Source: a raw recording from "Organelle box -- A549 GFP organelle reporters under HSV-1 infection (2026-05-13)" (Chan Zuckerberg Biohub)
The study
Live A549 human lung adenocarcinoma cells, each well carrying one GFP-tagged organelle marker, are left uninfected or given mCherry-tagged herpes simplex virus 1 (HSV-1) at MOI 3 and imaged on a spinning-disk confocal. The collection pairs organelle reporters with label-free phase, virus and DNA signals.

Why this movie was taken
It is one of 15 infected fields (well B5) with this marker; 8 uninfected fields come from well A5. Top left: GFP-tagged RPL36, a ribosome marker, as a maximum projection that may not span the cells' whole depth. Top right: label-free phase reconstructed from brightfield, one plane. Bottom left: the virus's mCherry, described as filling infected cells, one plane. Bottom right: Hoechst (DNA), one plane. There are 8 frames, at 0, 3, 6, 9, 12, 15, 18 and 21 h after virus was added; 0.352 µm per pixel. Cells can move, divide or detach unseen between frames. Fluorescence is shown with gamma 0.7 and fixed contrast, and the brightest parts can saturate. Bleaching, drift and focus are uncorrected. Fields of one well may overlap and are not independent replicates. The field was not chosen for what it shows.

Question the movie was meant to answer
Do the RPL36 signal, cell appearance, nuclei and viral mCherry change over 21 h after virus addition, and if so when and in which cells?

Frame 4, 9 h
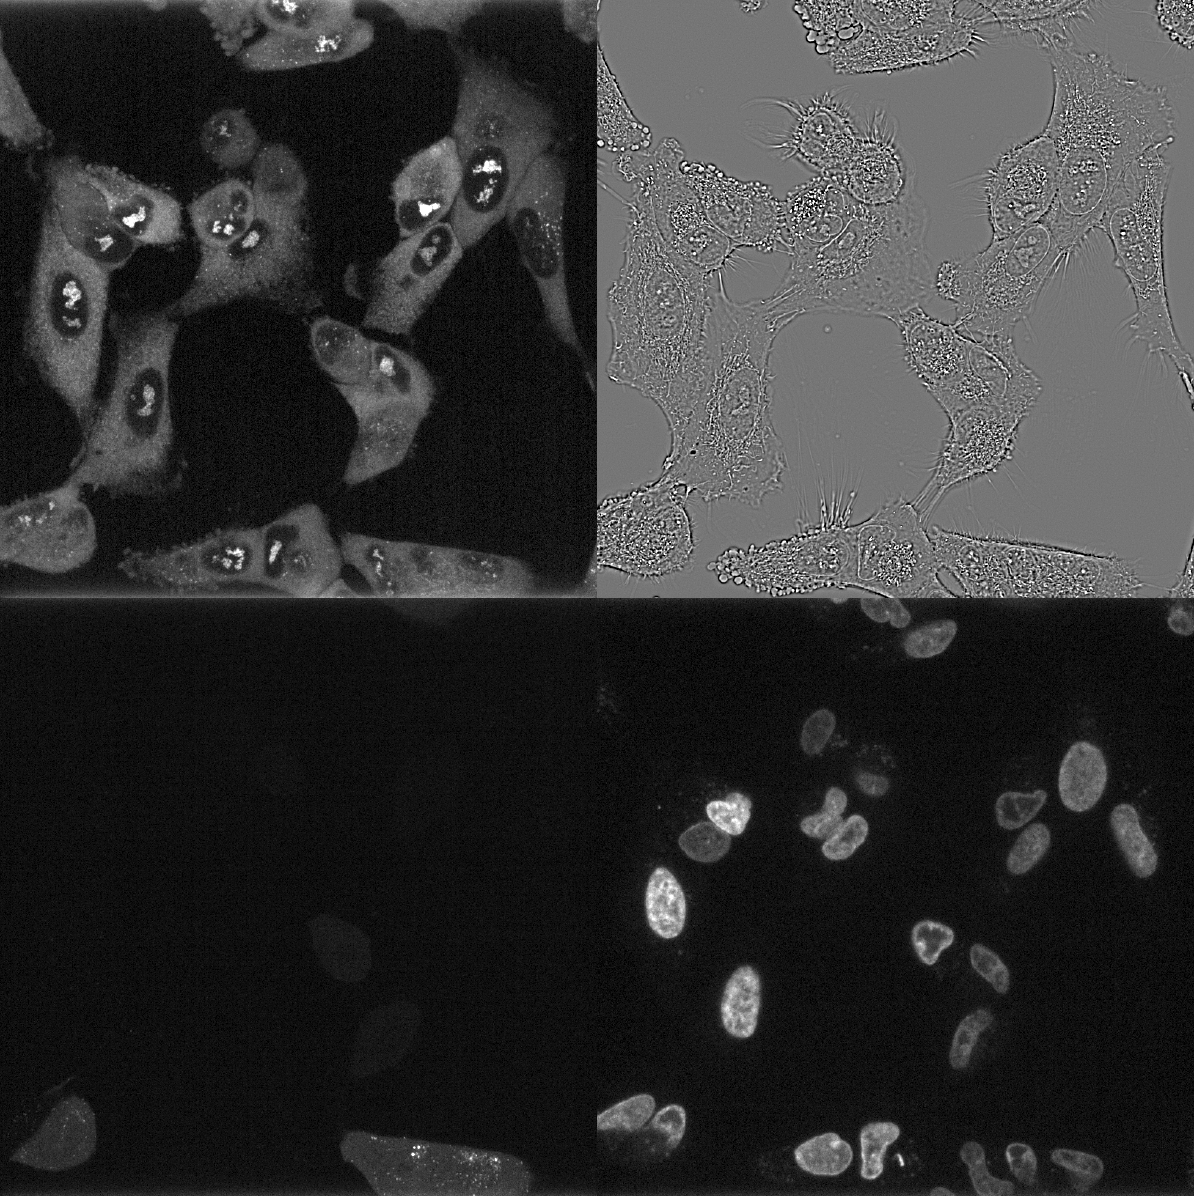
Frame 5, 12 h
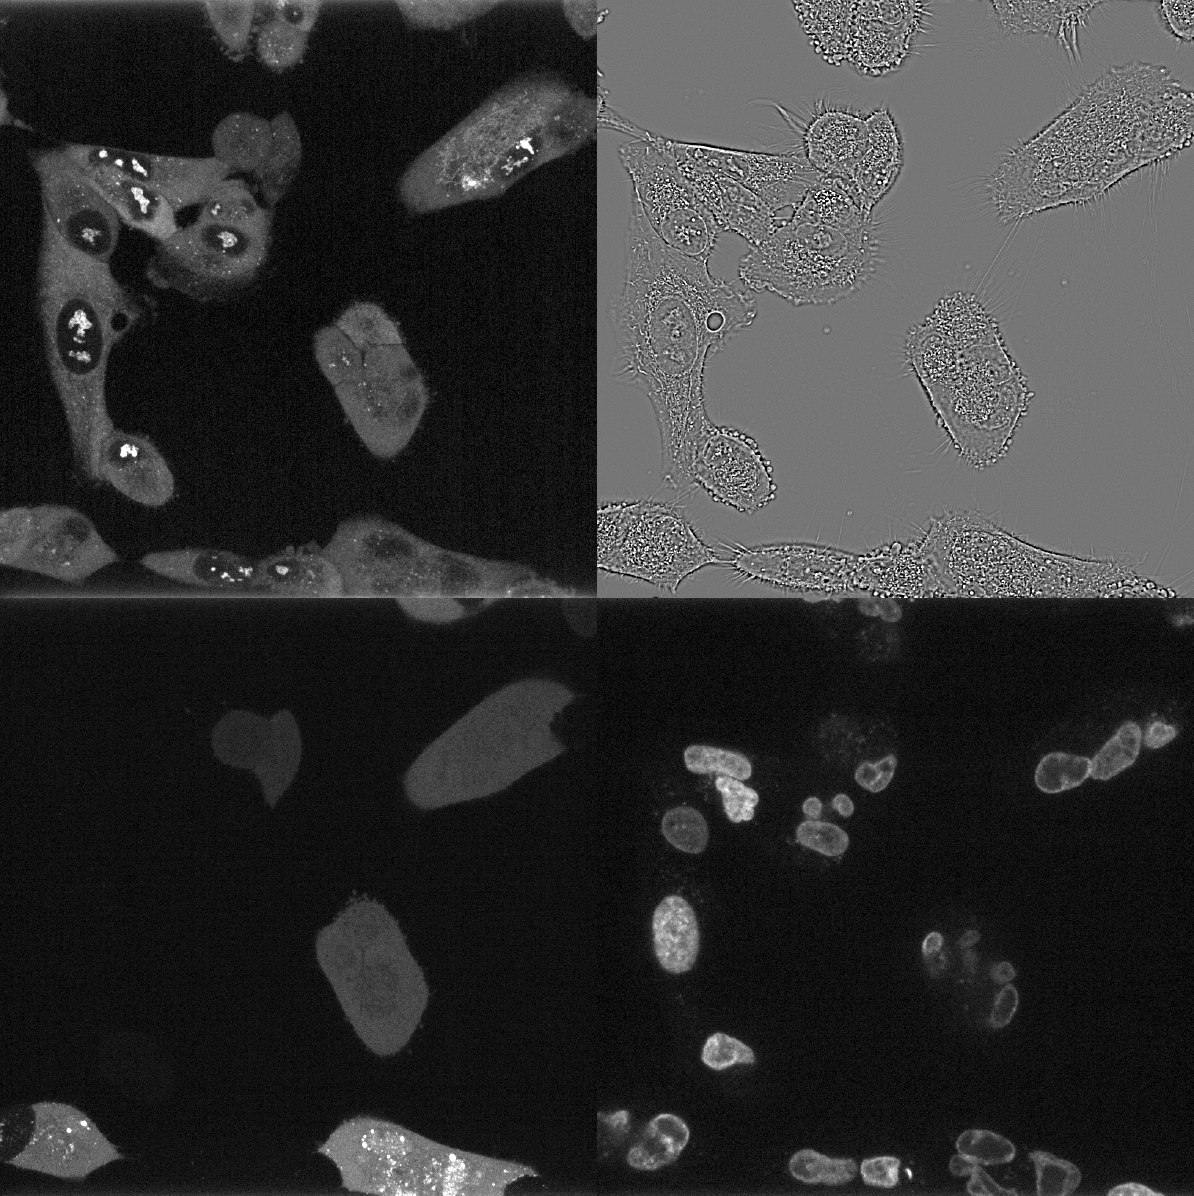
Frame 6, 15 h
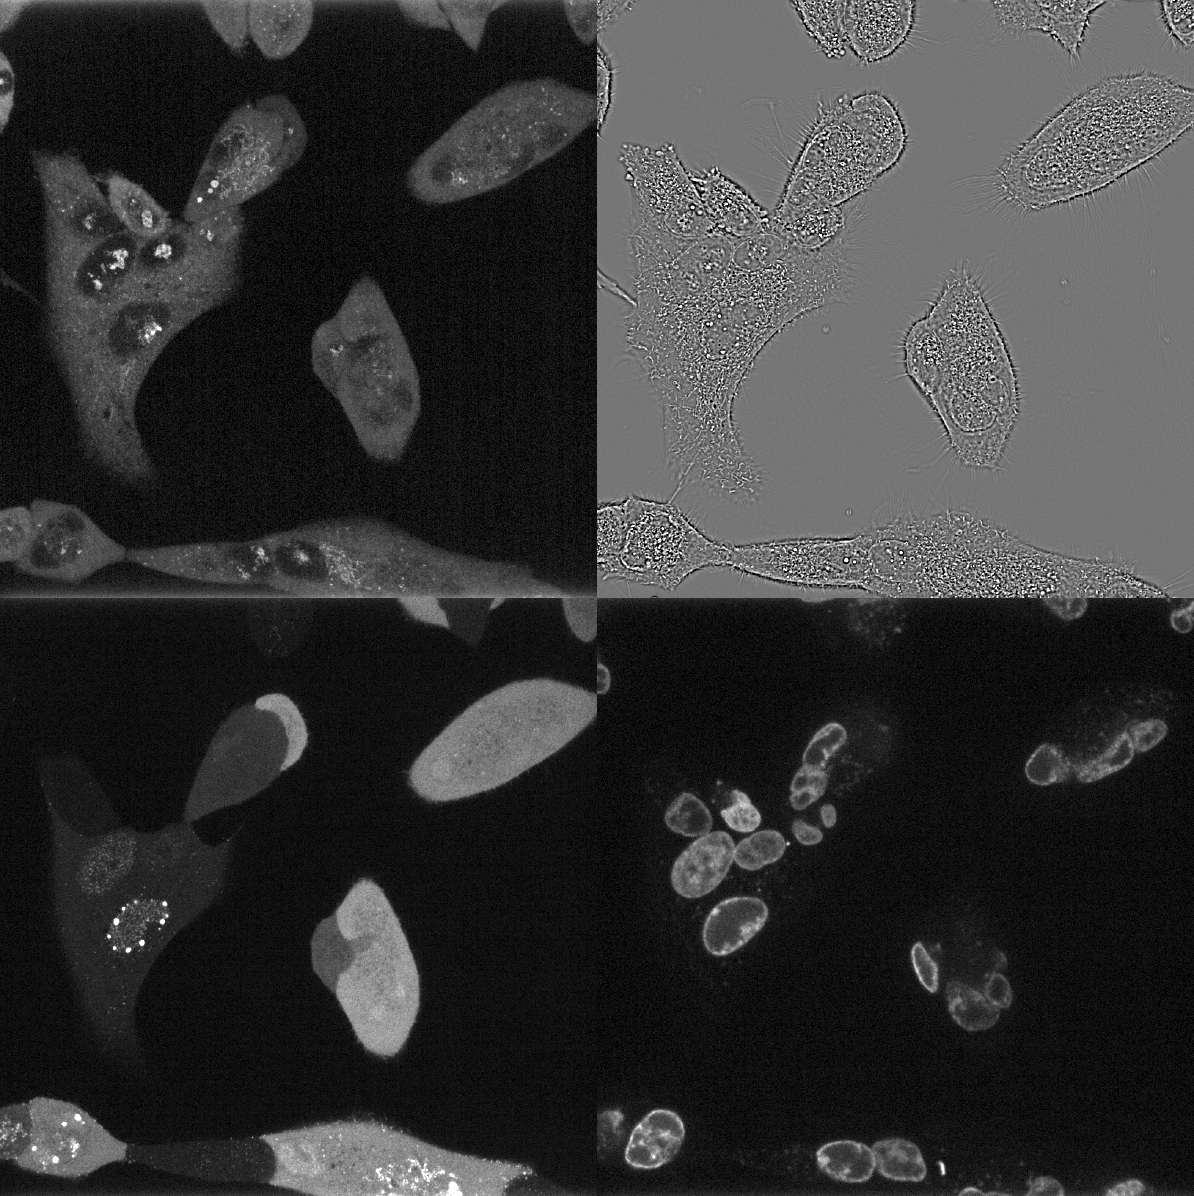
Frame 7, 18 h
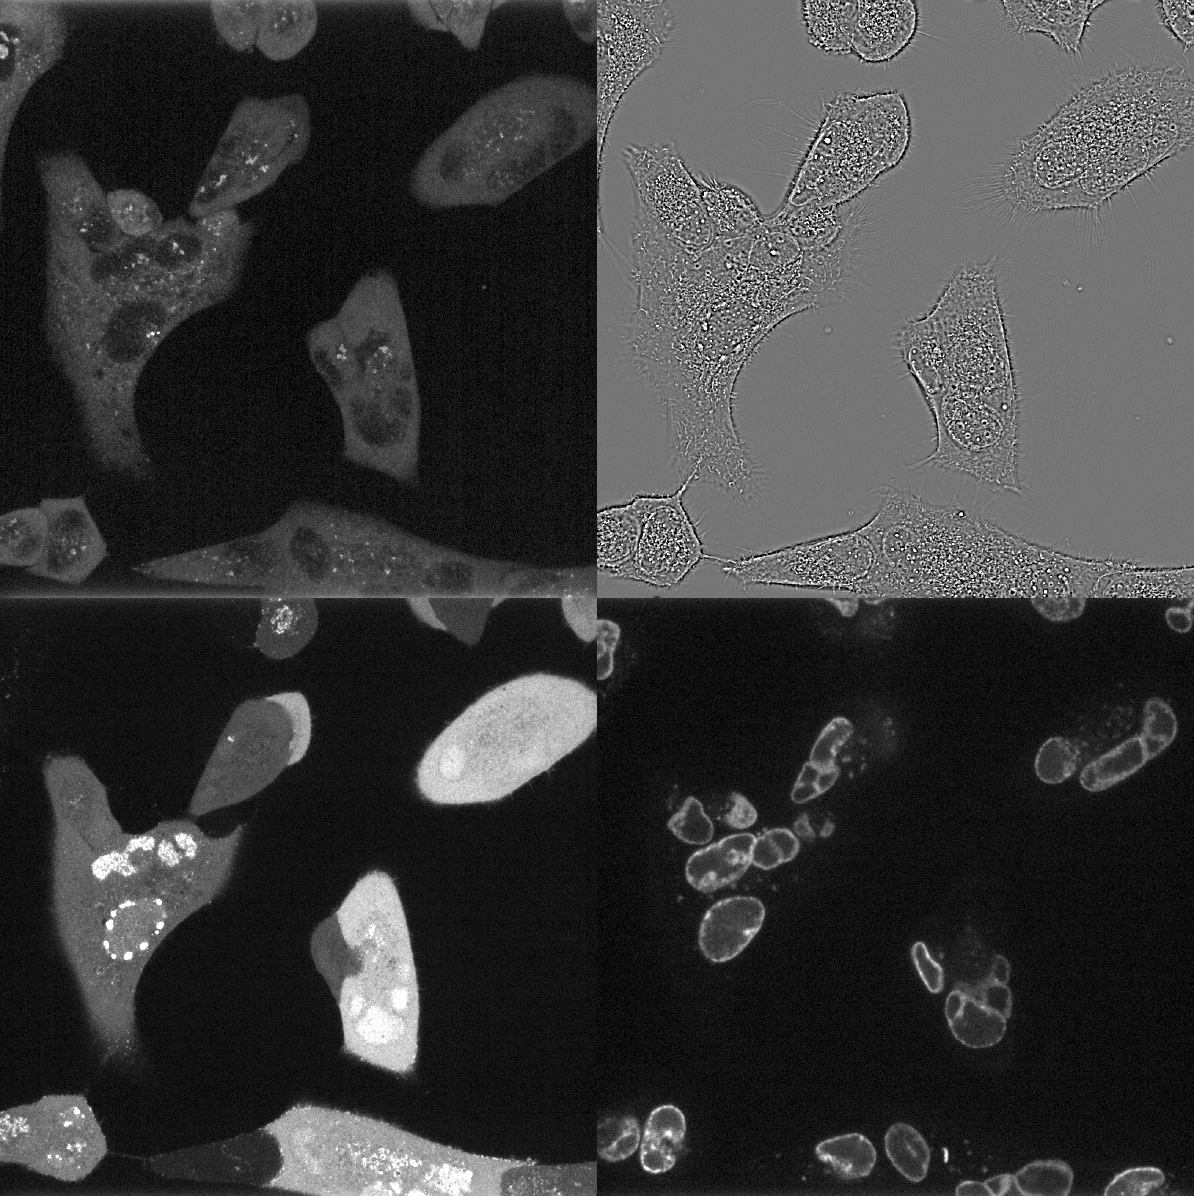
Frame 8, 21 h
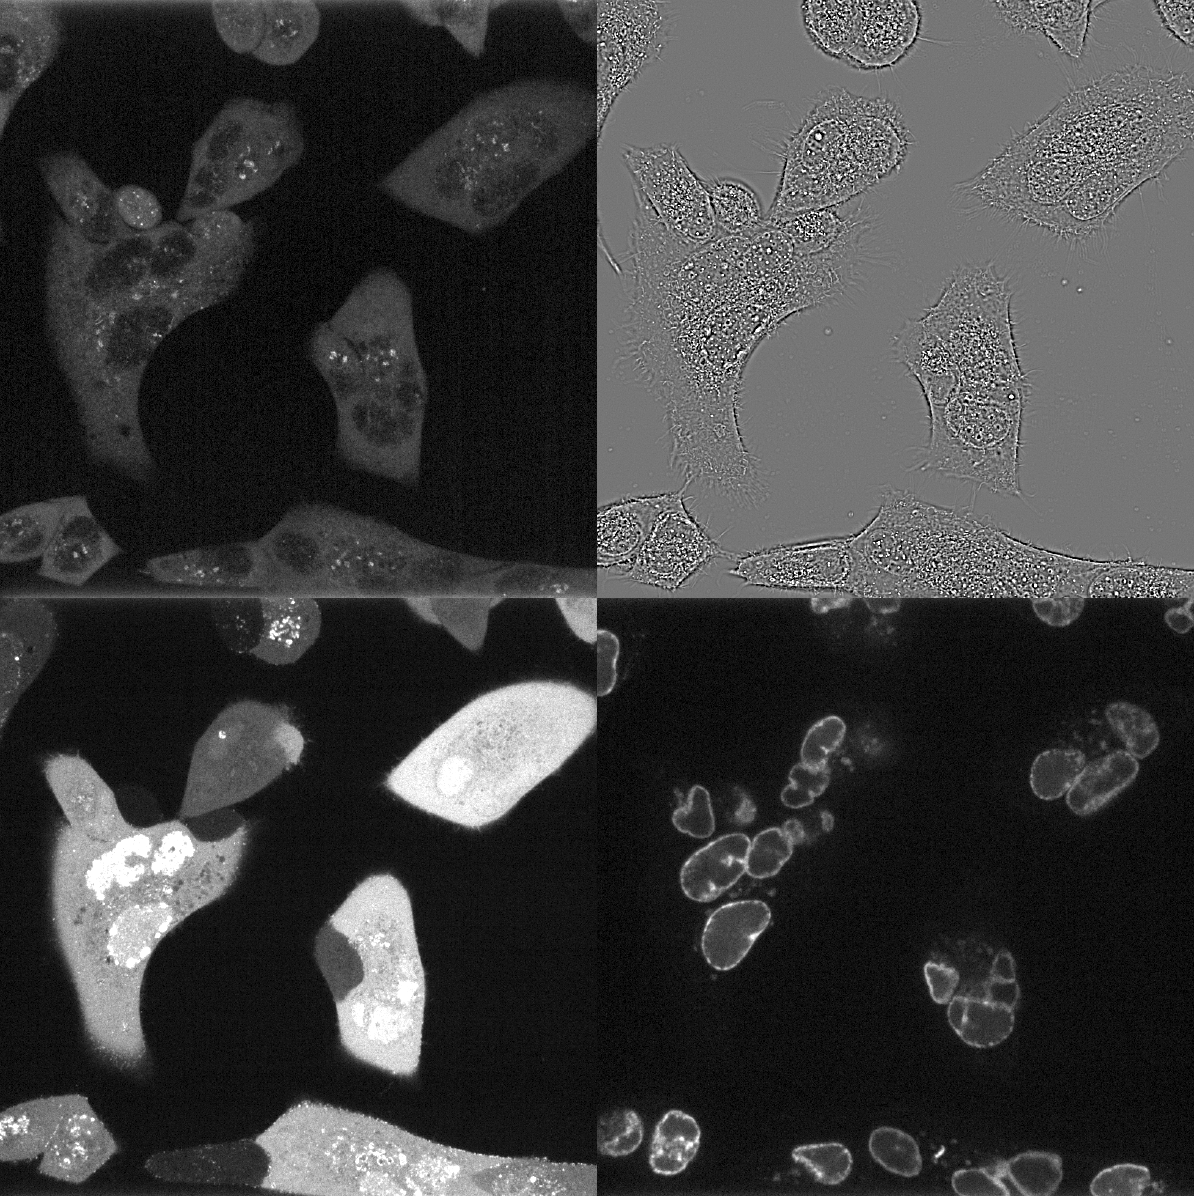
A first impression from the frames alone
Infections that start level then split: some cells stop accumulating mCherry while touching neighbours keep rising. Seen: at 12 h the trio and the upper pair show nearly even mCherry across their members. By 15 h each has a sharp step. The dim member then stays at roughly its earlier level to 21 h, while most strong cells climb toward saturation. The dim trio cell had already lost its nucleolus, so it is not uninfected. Known: single-cell HSV-1 studies report very variable outcomes, including abortive infection. Inference: nucleolar loss may need only early viral expression, and a later checkpoint (DNA replication, late genes, antiviral response) then decides between a plateau and full expression. If so, nucleolar collapse and productive late expression are separable steps. Slow expression rather than true arrest is the main alternative.

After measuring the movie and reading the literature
An early-leading infected cell stops brightening beside neighbours
In one cluster of herpes-infected lung cells, one cell was as bright with viral reporter as its neighbours at 12 hours and then almost stopped while they became more than four times brighter; one cell in another field behaved similarly, but most of the other dim cells first pointed out are slow or late rather than stopped.

No test here can place a viral checkpoint: there is no stage marker, inhibitor or mCherry z-stack, the reporter's promoter is unknown, and 4 of 15 infected fields, all from one well, were examined. What follows concerns reporter brightness only.

The claim that infections start level and then split holds at 1 of the 3 places named. In the central trio the dim cell reads 22, 128, 169, 178 and 159 from 9 to 21 h, while its lower neighbour reads 14, 143, 486, 776 and 762. It was slightly ahead, then level, then flat, so delay cannot explain it. It has its own nucleus, similar RPL36-GFP, a sharp border and a steady area.

The other places fail. The dim member of the upper pair keeps rising (84 to 193 from 15 h). The lower-edge cell is nearly flat at 50-59 but was never level and kept a nucleolus at 15 h. A top-edge dim cell rises from 37 to 204.

A similar cell appears in 1 of 3 other infected movies. In B_5_11 a cell that led at 9 h (85, against 23 and 14) ended at 138 while neighbours reached 753 and 694. It slowed rather than stopped: from 15 to 21 h it still rose 34%, against 51% and 67%. B_5_3 has one traced low plateau; B_5_15 shows slowing only. One uninfected field has no mCherry.

Several measurements speak against an arrested class. Of 20 usable discs, 5 level off below 200 but 8 level off at 200 or above, so ceilings look continuous. The trio dim nucleus looks ringed in Hoechst by 9 h, a change linked to replication compartments, whereas the B_5_11 nucleus becomes speckled; my rim measurement was too inconsistent to settle either. Bright trio cells fused between 12 and 15 h, which confounds the comparison, although merging cells at 112-146 cannot give 450.

Raw-data limits: GFP is a projection, mCherry and Hoechst are single planes, and frames are 3 h apart. These could hide overlap, a division or a change of identity, but do not create a stable step between two nucleated cells over three frames. Saturation only understates the contrast.

The nearest paper opened, PMC5676043, reports wide variation in HSV-1 reporter kinetics and a stop after mitosis. No mitosis was seen here. Early-positive, late-negative cells are also known. What remains new is at most 2 cells; the safest reading is known heterogeneity.

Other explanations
1. Delay at the same relative rate: contradicted for the trio cell; weakened for the B_5_11 cell, which led but still crept up; supported for the upper pair and top edge. About 5% for the trio.
2. Thin, overlapping or out-of-plane part of the bright cell: disfavoured by similar GFP, an own nucleus and a sharp edge. GFP is a projection and mCherry one plane, so not excluded; about 5%.
3. Fusion: the top and lower trio cells had a GFP border at 12 h and none at 15 h. It may equalise bright neighbours and confound comparison of a single dim cell with multinucleate bright ones. But cells at 112-146 merging cannot yield 450 in a similar total area (12786 px at 12 h; about 12100 px at 15 h), and an isolated cell in B_5_11 rises 34 to 634 without visible fusion. Contributor, about 25%.
4. Mitosis after onset halting expression (known, PMC5676043): no division seen from 0 to 15 h in the trio dim and low-left cells; the round B_5_11 cell was binucleate already at 0 h. 3 h gaps limit this; about 7%.
5. Loss of synthesis through cell sickness or host shutoff: outline and GFP persist; untested, about 25% as a mechanism within the main account.
6. Bleaching, saturation or display: not the cause, since neighbours in the same images rise and the dim cell is unsaturated.

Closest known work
NEAREST: PMC5676043 (opened, passages): live single-cell tracking of CFP-expressing HSV-1 in H1299 lung cancer cells; lag, slope and total expression vary widely, and 70% of cells dividing after onset show no further accumulation. Same: reporter accumulation that stops in single cells. Differs: 12 h, other cell line and reporter, stopping tied to mitosis, not seen here. Left as new: at most 2 cells that lost nucleoli, led or matched neighbours, and levelled off low without a seen division.
PMC6570482 (opened, passages): variable onset, rate and abortive infection in fibroblasts, ICP4-YFP time-lapse plus scRNA-seq at 5 h.
PMC12153267 (opened, passages): about 25% of HeLa cells at 24 h are IE-reporter positive and late-reporter negative; already shows separable early and late outcomes; sorted populations, not traces.
PMC10374626 (opened, passages): low (abortive), intermediate (secondary) and high infected classes; A549 included; fixed cells.
PMC10901367 (opened, passages): IE/late dual reporter in single neurons and Vero cells; variable time from early to late.
PMC7948757 (opened, passages): staged infection, heterogeneous at one time.
PMC13757682 (opened, passages): review of nucleolar disassembly and chromatin margination in HSV-1.
PMC3019417 (abstract only): nucleolar protein redistribution and UL24.

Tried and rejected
Automated watershed compartments with overlap linking merged or split some cells, including the level trio at 12 h, so key cells were re-measured with discs placed by eye. Nuclear/cytoplasmic mCherry (dim 0.98-1.06, bright 1.07-1.19) and Hoechst rim/interior ratio (dim 0.98, 1.46, 0.98; bright 1.05, 1.36, 1.21) are inconsistent between frames: they do not confirm the ringed look of the dim nucleus, which rests on the images. Post-mitotic arrest was checked on 0-15 h frames and not seen. Not run or not possible: all 15 fields, clustering of a plateau class, viral stage markers, inhibitor, z-stack. The 'trio bright R side' disc in a check fell off the cell and was discarded.

